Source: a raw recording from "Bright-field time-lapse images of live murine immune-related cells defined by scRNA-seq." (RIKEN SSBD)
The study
Single live mouse cells were filmed in bright field, then isolated by an automated cell picker and profiled by single-cell RNA sequencing, which gave each cell its type. One set covers three cell lines (T cell, leukemia, hematopoietic progenitor), the other primary blood CD4+ T, CD8+ T and B cells.

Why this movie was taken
It is one recording of many, made to pair live-cell images with sequencing-defined types. It shows one cell assigned to the T cell line; the three lines were apparently imaged as a mixture (inferred from the file name). No treatment, stimulus or control is recorded; medium, temperature and substrate are unknown. Greyscale transmitted light, 20x objective, one focal plane, no fluorescent marker: brightness is optical contrast and depends on focus. 30 frames, 1 min apart, 0 to 29 min. The field is a 32 x 32 µm crop, enlarged 4x from 100 x 100 pixels (0.08 µm per pixel as shown; true sampling 0.32 µm), with fixed contrast and no frames dropped or averaged. The crop appears re-centred on the cell in each frame, so travel across the dish cannot be read.

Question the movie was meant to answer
What do the outline, size and internal bright-field texture of a cell of this type look like, and do they change over 29 min?

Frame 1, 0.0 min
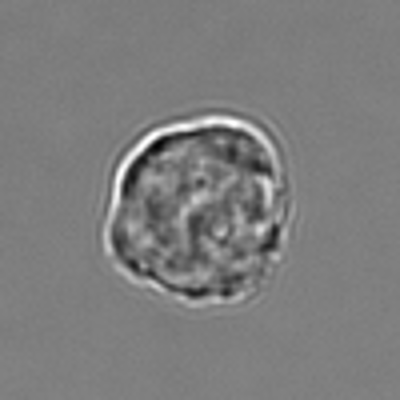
This is a single mouse cell, later assigned to the T cell line by its transcriptome. Beneath its membrane, a thin actomyosin cortex holds the cell under tension. In lymphocytes generally, local changes in that cortex and its attachment to the membrane drive ruffles, blebs and polarised crawling, often within a minute or so. A large nucleus usually fills much of such a cell, with mitochondria and vesicles crowded into the remaining cytoplasm. The recording asks how stable shape, size and internal texture are over 29 min without any recorded stimulus; contrast here comes from refraction, so it names no organelle.

At the start the cell is intact and rounded, with no tail or long protrusion to suggest sustained crawling. It spans about 14–15 µm, roughly twice a typical resting blood T cell, as expected for a growing, cycling line. Its cortex is not uniform: one side is smoothly arched, while the opposite flank has a broken, uneven edge, probably small ruffles or blebs, though membrane lying out of focus could look similar. The interior is coarsely textured, with a curved central ridge that may be a nuclear fold or boundary, and a small round body beside it, possibly a vesicle. Neither condensed chromosomes nor a cleavage furrow is evident, so interphase is likely.

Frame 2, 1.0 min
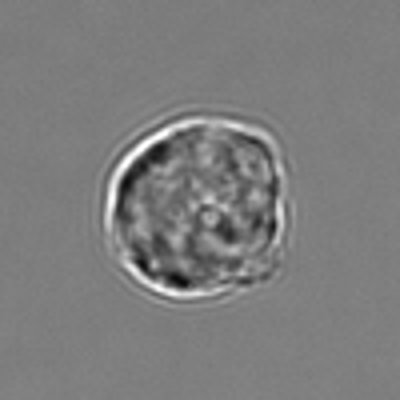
The cortex is remodelling within a minute, while the cell keeps nearly the same size, about 14 µm across. Along the previously broken flank the membrane has drawn into a more continuous edge, and the irregular part is now confined to one corner, where a thin, wrinkled flap projects 1–2 µm beyond the denser cell body. This favours real ruffling over static, out-of-focus membrane. Probably actin-driven folds collapsed along most of the flank and persisted or re-formed at the corner, with cortical tension rounding the rest. A slight roll of a loosely attached cell could also bring a different profile into focus.

The interior has rearranged too. The curved central ridge is no longer recognisable, so a stable nuclear fold is now less likely than a transient surface fold or a structure that left the focal plane. A round body remains about 1 µm nearer the centre, possibly the same vesicle. One ruffled corner does not establish polarity or crawling.

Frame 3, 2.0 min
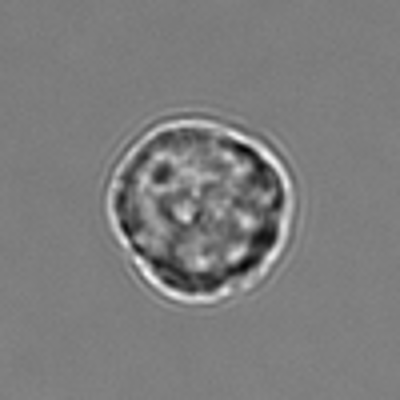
The cell has rounded up further, probably because the corner flap was pulled back or folded into the cell body as cortical tension evened out. No flap projects there now; only a small notch with a frayed edge remains, and the flank next to it has become a smooth arch. The diameter stays about 14–15 µm, so the membrane was rearranged without evident swelling or shrinkage.

The surface is not uniform, though. Next to the notch, a shallow bulge about 8 µm wide is set off by a kink at its far end, with curved lines just inside its edge. This could be a broad, low bleb or a fold overlapping the body; one frame cannot separate them.

Inside, a dark round spot about 1.5 µm across has appeared near the opposite edge, and the central bright body is displaced by about 2 µm, if it is the same one. With so much texture changed at once, rolling or a focus shift is as plausible as organelle transport.

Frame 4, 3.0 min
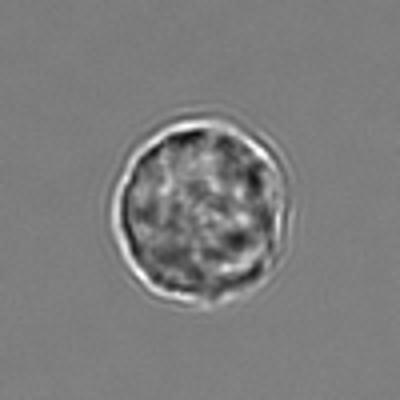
The cortex keeps shifting its weak or folded sites around the cell without changing overall size, still about 14–15 µm across. The shallow bulge is gone: its far kink has vanished and that flank now follows a smooth arc. Seen in one frame only, it lasted less than two minutes. That fits a low bleb pulled back by actomyosin, since blebs in Arp3-depleted T cells expand in about 19 s and retract in about 32 s (PMC7028084), though a flattening fold would look the same.

Activity is now clearest on the flank beyond the old notch, where the edge is faint and doubled and a pale strip about 1 µm wide lies outside the darker cytoplasm. This is probably a thin ruffle or organelle-poor bleb, though an edge tilted out of focus could mimic it; other cells of this line in the same study also have a fainter rim toward roughly this side, so optics may contribute. A small pointed kink sits about 2 µm from where the notch was, possibly the same fold shifted.

The dark spot is no longer where it was, and a similar one lies about 8 µm away. Nothing links the two, so rolling or refocusing remains likelier than transport. No stable front or rear has formed.

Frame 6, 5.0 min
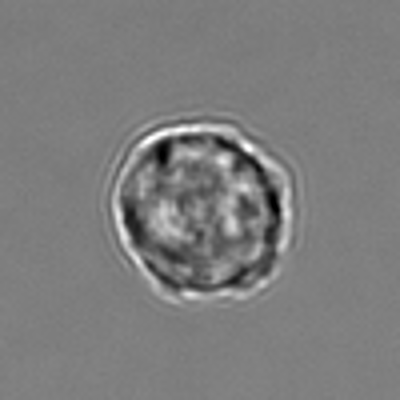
The T cell is still blebbing or ruffling, and by 5 min several low protrusions are spread around its edge instead of one dominating. At 4 min, a thin, folded lobe about 3 µm wide stood out between the pointed kink and the doubled edge, while the opposite side dipped inward. A minute later this lobe has flattened to a low swelling and the dip has filled out, but another shallow bulge sits at the far end of the doubled-edge flank and a third beyond the old kink.

Beneath the bulges, a smooth dark boundary lies about 1–1.5 µm inside the sharp outer edge. This fits membrane lifted off the cortex with few organelles beneath it, and makes a merely tilted edge less likely at 3 min; overlapping ruffles remain possible. Actomyosin probably pulls one lobe back while others form where membrane attachment is weak.

The cell keeps its 14–15 µm diameter and gains no lasting front. Part of its interior pattern carried over from 3 to 4 min, and a dark body beneath the dipped membrane stayed within about 1 µm from 4 to 5 min as the dip filled. Most other texture had changed by 5 min, so only this body, possibly an organelle near the cortex, can be followed.

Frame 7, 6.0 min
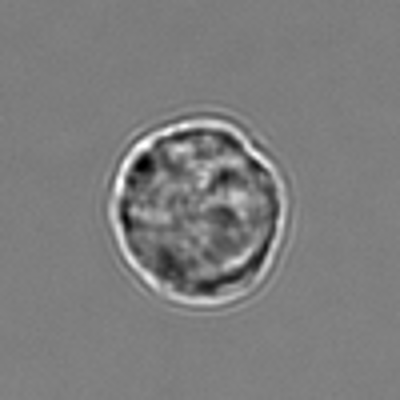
The T cell has pulled most of its low protrusions back into a nearly smooth, taut outline, so this looks like a lull in blebbing or ruffling. The three bulges seen a minute ago have flattened, probably because actomyosin rebuilt beneath them and drew the membrane in. The cell still measures about 14–15 µm across, arguing against gross swelling or shrinkage. One shallow dent persists where the flank bulge began, perhaps a fold or a site where the cortex pulls harder.

Retraction is not complete everywhere. Beside the former frayed corner, a pale crescent about 1 µm wide lies between the smooth outer membrane and a dark inner band. This fits a broad, low bleb with few organelles beneath it, or a fold seen edge-on. A bright arc about 4 µm long borders the band inside; it could be a cytoplasmic or nuclear boundary.

A dark body near the opposite edge may have shifted almost 2 µm along the cortex, but rolling or refocusing could also explain this.

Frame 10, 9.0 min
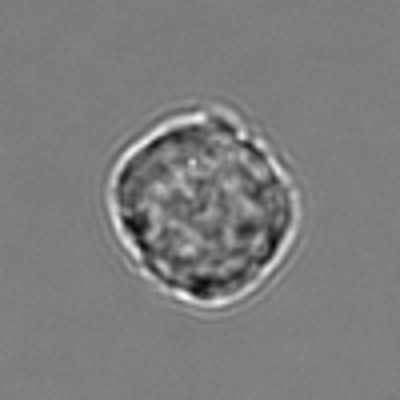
The lull has ended: the T cell is blebbing or ruffling again, mostly on the dented flank. A thin, frayed fold rose over the dent at 7 min; by 8 min that flank had straightened while low bulges swelled beside it and on the opposite side. Both bulges have now largely flattened, and a lobe about 3 µm wide stands near the former dent. Such recurrence probably marks weaker cortex or membrane attachment, although rolling could bring different folds into profile. The pale crescent from 6 min has also gone, consistent with a resorbed bleb.

The cell has become more angular, about 15–16 µm across including the lobe. This could reflect uneven cortical tension or slight flattening, and does not show a volume increase.

Inside, the dark peripheral body and a bright central patch kept similar places from 6 to 8 min while the edge changed, so some structures can be followed briefly. Both were lost by 9 min as the texture became finer, probably through rolling or refocusing.

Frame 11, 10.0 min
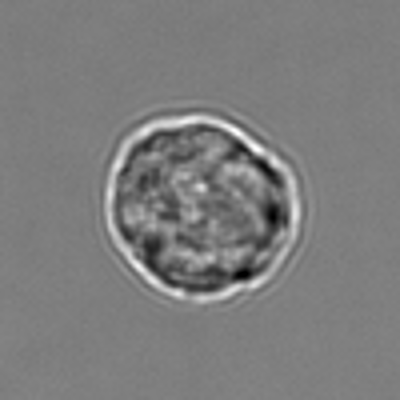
The T cell has drawn its lobe back in and returned to a nearly continuous, taut edge, ending a bout of folding that kept this flank uneven in one form or another from 7 to 9 min. The lobe itself was seen only at 9 min, so it lasted less than two minutes. Where it stood, the membrane is now smooth and slightly flattened, probably because actomyosin contracted beneath it. Retraction also explains the return to about 15 µm across, with no need for volume loss.

The outline still undulates: one shallow dent lies on the smooth arch beside the former lobe, and a small notch has appeared at the opposite end of the cell. These may be sites of stronger cortical pull or folds left by retraction, not new protrusions.

Inside, a pale arc now borders a finer-textured region about 5 µm wide, with dark bodies between it and the edge. This could be part of the nucleus with organelles crowded beside it, but its sudden appearance also fits rolling or refocusing. A bright granule lies about 2 µm deeper than a similar one at 9 min; its identity is uncertain.

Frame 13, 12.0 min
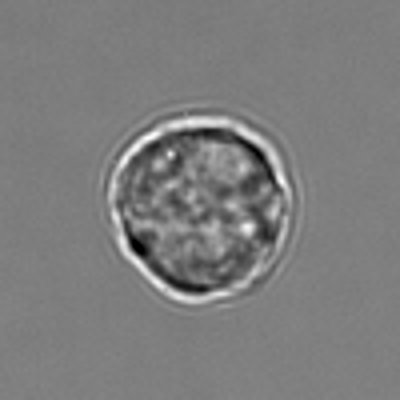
The T cell is still remodelling its surface, but the active site is now the flank beside the small notch seen at 10 min. There, by 11 min, a folded lobe about 3 µm wide had risen with a faint outer edge, and by 12 min it had flattened to a doubled edge. A low bleb or ruffle drawn back by the cortex would do this. A brief break in the outline on another flank closed in the same minute, and the earlier dent on the arch has filled out. The cell remains 14–15 µm across with no lasting front, which fits local shifts in cortical tension or membrane attachment more than a volume change.

A very dark body just under the membrane stayed within about 1 µm of its place from 11 to 12 min, so at least this body, perhaps an organelle held near the cortex, did not travel far. The rest of the texture was replaced, so the whole cell may still have rolled or shifted focus around it. Several bright granules have appeared, perhaps vesicles or lipid droplets moving into focus, but none can be traced back.

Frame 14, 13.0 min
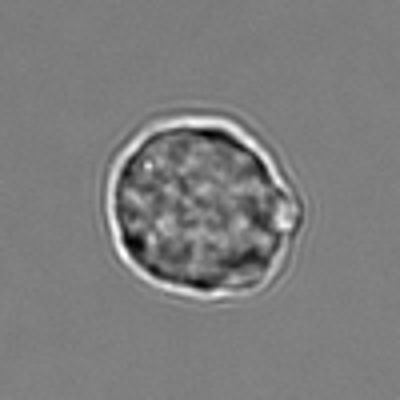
The T cell has pushed out a new, narrow protrusion while the rest of its cortex stays taut. It projects about 1.5 µm from a base roughly 3 µm wide, where a minute ago the edge was thin and slightly kinked over a bright patch, about 4–5 µm from the doubled edge. It is probably a small bleb, with cytoplasm pushed out where cortex or attachment is weak, but its angular, dark-rimmed tip also fits an actin-rich fold.

The doubled edge itself has swollen into a low bulge. A dark band lies about 2 µm beneath its smooth outer membrane with paler cytoplasm between, which favours a broad bleb with few organelles, though overlapping folds remain possible. The main body stays about 14 µm across, so neither bulge implies a volume change.

The dark body under the opposite membrane has again barely moved, which makes the protrusion likelier to be a real local change than a profile brought in by a large roll. The rest of the texture did not persist, so some rolling or refocusing remains possible. A bright granule lies about 2 µm from a similar one at 12 min; it may have moved, or a different one may have come into focus.

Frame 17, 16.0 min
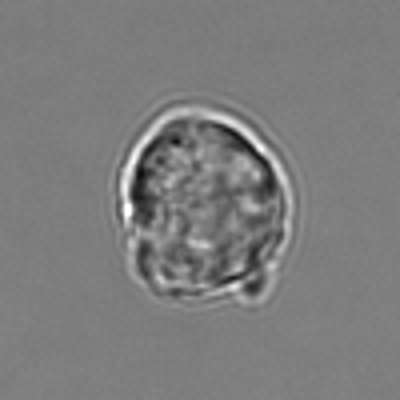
The T cell has concentrated its surface activity at one end, so its cortex is briefly more polarised than before. The narrow protrusion was withdrawn by 14 min and the broad bulge beside it smoothed, consistent with cortical retraction. The flank over the dark body then straightened, and by 15 min it had broken into small folds. Now the far end is a smooth, taut dome, while the opposite end has doubled edges and carries a new knob about 2–3 µm across.

The knob is probably a bleb or a compact membrane fold; its dark centre may be cytoplasm or a lens effect. The body has become slightly elongated, roughly 13.5 by 15.5 µm, which uneven cortical contraction could explain without volume loss. A uropod-like rear is possible, but one frame does not establish crawling.

The dark body and a bright granule stayed within about 1–2 µm of their places until 15 min, then were lost as the interior texture changed. Rolling may therefore contribute to the last minute's change of shape.

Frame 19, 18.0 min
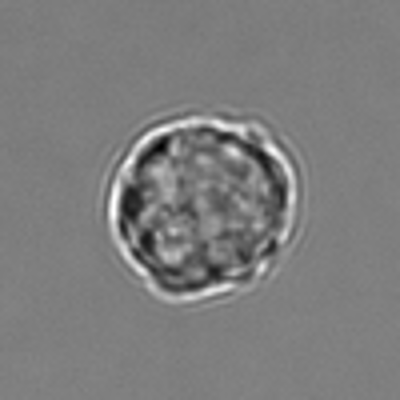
The T cell has lost its brief polarity and rounded up again, so the knobbed end was not an established uropod. By 17 min the knob was gone and its flank smooth, probably because the cortex drew it in, while the formerly taut dome had become a low peak. That peak has now flattened, and a new knob about 2 µm wide stands on the flank beside it. The cell is almost circular, about 14.7 µm across, which fits redistributed cortical tension rather than a volume change.

The opposite end remains active: a shallow bulge has an inner dark line beneath its outer membrane, as in a low bleb or overlapping fold, and the edge breaks near the old knob.

A dark granule and a fainter neighbour lay within about 1 µm of similar ones from 16 to 17 min, but the rest of the texture did not carry over, so rolling could still have turned the old knob out of profile. By 18 min only a dark wedge under the membrane lies there, and other dark patches line that side; they may be organelle-rich cytoplasm, but refocusing could contribute.

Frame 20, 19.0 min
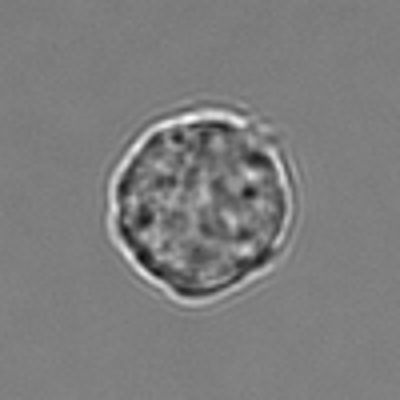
The T cell is retracting one surface fold while its opposite end tightens, so activity has swapped places again without a lasting front. The knob of 18 min no longer projects as a compact body; at its site the sharp edge is interrupted for about 2.5–3 µm by faint, frayed membrane. A collapsing bleb or ruffle would leave this, with thin folds tilted out of focus. Membrane rupture is unlikely, because the cell keeps its strong contrast and size.

At the opposite end, the shallow bulge has lost its inner line and narrowed to a blunt corner with one dark boundary close beneath the membrane, and the nearby break has largely closed. Cortex rebuilding under a bleb and contracting would do this. The cell is slightly longer along this axis, about 15.5 by 14.7 µm, which fits uneven tension.

The dark patches lining one side have thinned and smaller dark granules appear deeper inside, including one about 3 µm from the edge. Refocusing or rolling could explain that as well as organelle redistribution.

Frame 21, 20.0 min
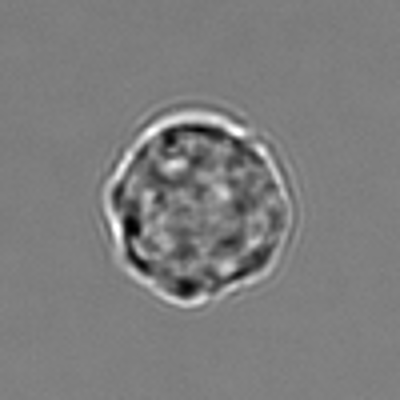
The T cell is resealing a smooth edge where the last knob collapsed, while its cortex is buckling into low lobes elsewhere. The frayed gap of 2.5–3 µm has narrowed to a notch about 1 µm wide, with sharp membrane on both sides and a dark band beneath. This fits a bleb or ruffle almost fully retracted, with cortex probably rebuilt below, and further weakens membrane rupture.

At the opposite end, the blunt corner has become a rounded lobe about 4–5 µm wide between two shallow dents, with a dark body beneath its membrane. A low bulge has also risen on one adjoining flank, and the other has a faint, doubled edge. Uneven cortical pull could produce this alternation of dents and lobes; the cell keeps nearly the same size.

Two dark bodies near the edge lie within about 1.5 µm of similar ones at 19 min. Dark bodies are so common along this cell's edge that such a match can arise by chance, and a new bright patch nearby suggests some refocusing. Rolling therefore cannot be excluded.

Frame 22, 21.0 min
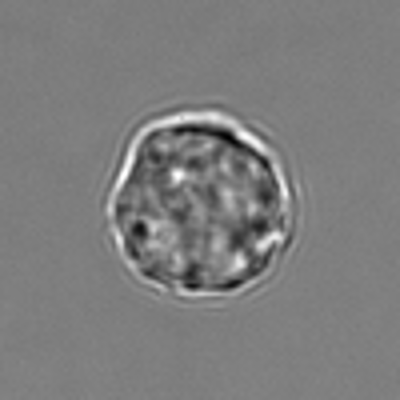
The T cell has pulled in its rounded lobe and finished resealing the old notch, while a new fold forms on an adjoining flank. The lobed end is now a shallow, flattened arc, bringing the cell from about 15.5 µm back to 14.6 µm along that axis. Cortical contraction explains this without volume loss. The edge is continuous where the last knob collapsed, further weakening membrane rupture there, but a break about 1 µm wide has opened beside the retracted lobe, probably where two membrane folds overlap.

On the flank that had the low bulge, a bright streak runs about 2 µm inward from the edge, with faint membrane outside it. This is probably a cleft between a collapsing bleb or ruffle and the cell body; being one-sided, it does not suggest a cleavage furrow. The flank opposite has flattened slightly.

A dark body near the membrane and a bright patch deeper inside lie within about 1 µm of similar structures at 20 min, so large rolling is unlikely to explain these edge changes.

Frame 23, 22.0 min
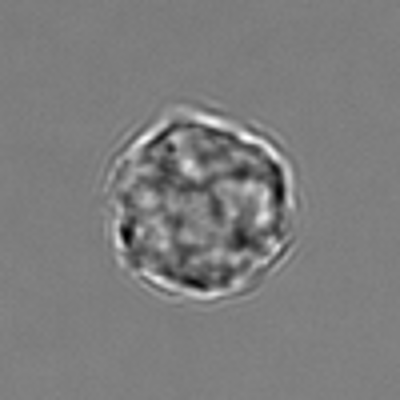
The T cell has collapsed the fold on its cleft flank while new slack or bulging membrane appears on the opposite side, so the active site has shifted again. The 2 µm inward streak has gone, leaving a nearly straight, faint, doubled edge. A bleb or ruffle flattening against the body would do this, and loss of the cleft further weakens any reading as a cleavage furrow. The small break beside the retracted lobe has closed too.

Across the cell, the slightly flattened flank has filled outward and its edge has become faint and layered, probably a low bleb or overlapping ruffle. The adjoining smooth arch has drawn into a blunt corner between straighter sides, which fits uneven cortical tension. The cell stays about 15 µm across.

The dark body now lies about 1 µm closer to the membrane, while a bright patch deeper inside has shifted by a similar distance roughly the other way. They did not move together as a rigid whole, and most texture between them changed, so local rearrangement, a small roll or refocusing could each contribute. A smoother central area bordered by dark bands could be nucleus, but refocusing could also reveal it.

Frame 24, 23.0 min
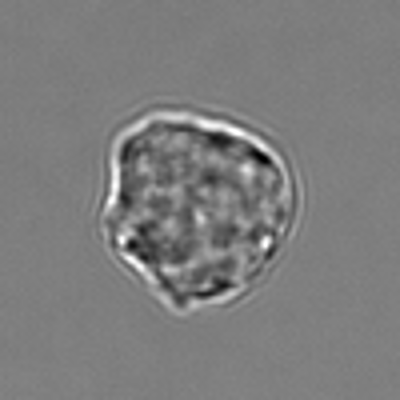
The T cell has pulled its cortex into an angular, drop-like shape, probably by tightening some flanks while membrane gathers at the corner between them. On the side that was faint and layered a minute ago, most of the edge is now sharp and slightly dented, leaving only a faint-edged lobe about 2–3 µm wide. A low bleb or ruffle largely drawn in would do this. Beyond that lobe, the flank has straightened over about 6 µm and ends in a new point projecting roughly 1 µm, either a membrane fold or a small actin-rich protrusion.

Across the cell, the collapsed fold has rounded into a dome, though its edge is still faint over a small bright granule, and the blunt corner has broadened into an arch. The cell measures about 16 by 15 µm including the point, so uneven tension suffices without a volume change. Polarity is possible, but similar shapes dissolved within minutes before.

A dark body beneath the faint lobe, now with a bright spot beside it, lies within about 1 µm of one at 22 min and is probably the same. Most of the interior texture changed, however, so rolling or refocusing may still contribute to the new profile.

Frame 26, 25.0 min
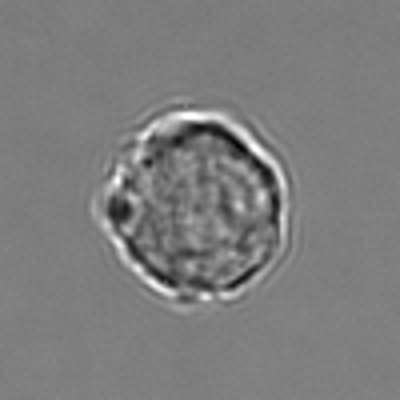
The T cell has lost its drop shape and now concentrates its folding on one flank, so the 23 min polarity was again transient. By 24 min cortical tension had probably drawn in the point and rounded the cell to about 14.7 µm, while a faint, doubled edge, probably a low bleb, rose on the side across from the lobe. By 25 min that side was sharp and taut.

At the old lobe, a dark spot ringed by a bright halo, about 2.5 µm across in all, stood out at 24 min. A dark body with a bright spot beside it lay about 2 µm away at 23 min, so it may be that body, now seen as a rounded, refractile granule. It is now broader, unringed and sits in a blunt corner. A vesicle or droplet near the membrane changing focus would do this; so would a small bleb or knob seen end-on and then swinging into profile. Beside it, about 5 µm of edge has broken into frayed folds, with a pale crescent beyond, probably ruffles and a low bleb. A smaller gap has opened near the former point.

The cell remains about 15 µm across, without evident swelling. The interior looks finer and dark-rimmed, but refocusing could produce that.

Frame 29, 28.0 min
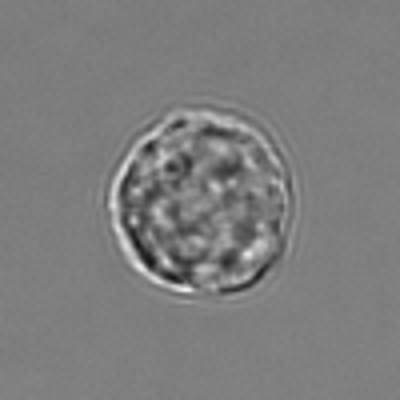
The T cell has drawn in its folded flank and the blunt corner and become almost circular again, about 14.7 µm across, so cortical contraction probably restored the shape without evident swelling or shrinkage. The frayed folds went first, leaving a sharp edge by 26 min. The corner lasted longer: it jutted out beside a dented flank, narrowed by 27 min to a point about 1 µm long, and was gone by 28 min.

The dark spot stayed at the corner until 27 min, moving only about 1 µm as it shrank from about 2 to 1 µm, and then lay at the base of the point. By 28 min it is gone together with the point, and a small bright granule lies about 1 µm from its place. Loss with the point suits the neck of a shrinking bleb or fold; a vesicle or droplet that changed focus, and so contrast, is as possible.

A shallow lobe and a thin, doubled edge on the far flank may be renewed low blebs or ruffles, though the rim is often faint on that side and optics may contribute. A dark patch about 3.5 µm long appeared beneath the smoothed flank only at 27 min, and the interior is now coarser; refocusing or rolling could explain both.

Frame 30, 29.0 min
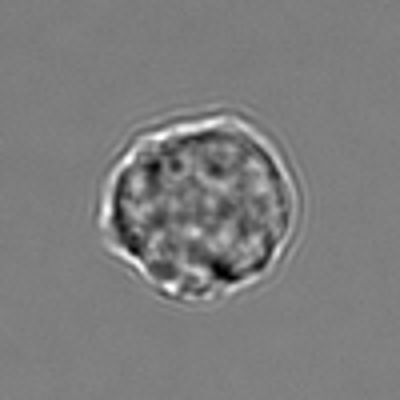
The T cell has started another bout of cortical remodelling, so the near-circular shape of 28 min was again only a pause. Where its edge was interrupted for about 2 µm, a lobe about 4 µm wide now bulges slightly, with a bright curved boundary and a very dark body beside it. This is probably a low bleb or folded ruffle; the dark body could be crowded cytoplasm or a lens effect. The adjoining flank has dented inward and ends in a blunt corner, while the shallow lobe has given way to a straight flank meeting a second corner. The thin, doubled edge has become one smooth contour. Uneven cortical pull explains this, and the cell's lengthening to about 15.6 by 14.8 µm needs no volume increase.

Two dark granules lie within about 1 µm of similar ones a minute ago, one of them ringed like a vesicle, so part of the cell may have kept its orientation. Most other texture was replaced, so rolling or refocusing remains possible. Over 29 min the cell kept its size without lasting polarity, while its outline changed within minutes and its texture was only briefly traceable.

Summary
This T-line cell stays rounded because a contractile actomyosin cortex probably holds its membrane under tension. Where cortex or attachment weakens, low blebs or ruffles rise, then are drawn back. At 0 min one flank was frayed. By 2 min a corner flap had gone, and by 5 min several low bulges ringed the cell. A lull at 6 min left a nearly smooth outline, with a dent and a pale crescent. Folding resumed from 7 min and changed sites repeatedly: a narrow protrusion at 13 min, a knob at 16 min opposite a taut dome, and near-circular rounding at 18 min with a new small knob. A cleft at 21 min was gone by 22 min, and the drop shape of 23 min was lost by 24 min. The cell was almost circular again at 28 min and angular, with a new lobe, at 29 min. Most distinct protrusions appear in a single frame, so they lasted less than two minutes and may have lasted only seconds; blebs in Arp3-depleted T cells expand in about 19 s and retract in about 32 s, whereas control cells there showed none (PMC7028084). No lasting front, division or gross swelling appeared. Blebs, ruffles and rolling were not fully separable.

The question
The movie answers this partly. Size is clearest: the cell stays about 14–15 µm across, varying by about 2% on average with no clear swelling or shrinkage and brief elongation to about 16 µm, although one focal plane cannot measure volume. Its outline is basically round but changes every minute, as shown by the frayed flank at 0 min, smooth edge at 6 min, knob at 16 min, cleft at 21 min and angular contour at 29 min. Its interior is coarse and granular, with dark bodies near the membrane. Most texture is replaced within a minute: only a few steps (such as 6 to 8, 14 to 15 and 20 to 21 min) keep more of it than distant frames share by chance. Focus or rolling may cause much of this, so organelle movement is not resolved. Three other T-line cells from the same study also stayed round with shifting low protrusions, though one was clearly larger and looked different inside, while two leukemia-line cells were elongated and formed tails or knobs. Roundness without a tail may thus be typical of this line; texture cannot be judged from so few cells.

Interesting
1. Smoother outlines (6 and 10 min) fall between bouts of folding. Cycles of cortical weakening and contraction could cause this, but the ups and downs are no more regular than chance order, the rounder shapes of 18 and 28 min still carried a knob or a doubled edge, and one-minute sampling misses fast blebs. Film membrane and F-actin every few seconds, with and without myosin or Arp2/3 inhibition.

2. The rim is faint or folded more often around one broad side (for example 0, 3, 16 and 21 min). This could mark weak membrane attachment or an abortive uropod, but confidence is low: the other T-line cells also show a rim that is brightest toward the same general direction, so tilted illumination or focus probably contributes, and rolling could bring different surface there. Repeat with the dish turned, and label ezrin/moesin and the centrosome, using a fixed surface mark to track rotation.

3. Dark bodies near the edge sometimes persist while nearby membrane reshapes (6–8, 11–15 and 20–22 min, and perhaps on to 27 min, when a spot vanished with the last point). The most prominent bodies find a match within 1 µm in about half of one-minute steps, against about a quarter between frames far apart in time, so brief persistence is moderately certain but a single match proves little. They may be cortex-tethered organelles, vesicles, or in the last case a bleb neck; identity is uncertain. Test with z-stacks and mitochondrial, lysosomal and membrane dyes.

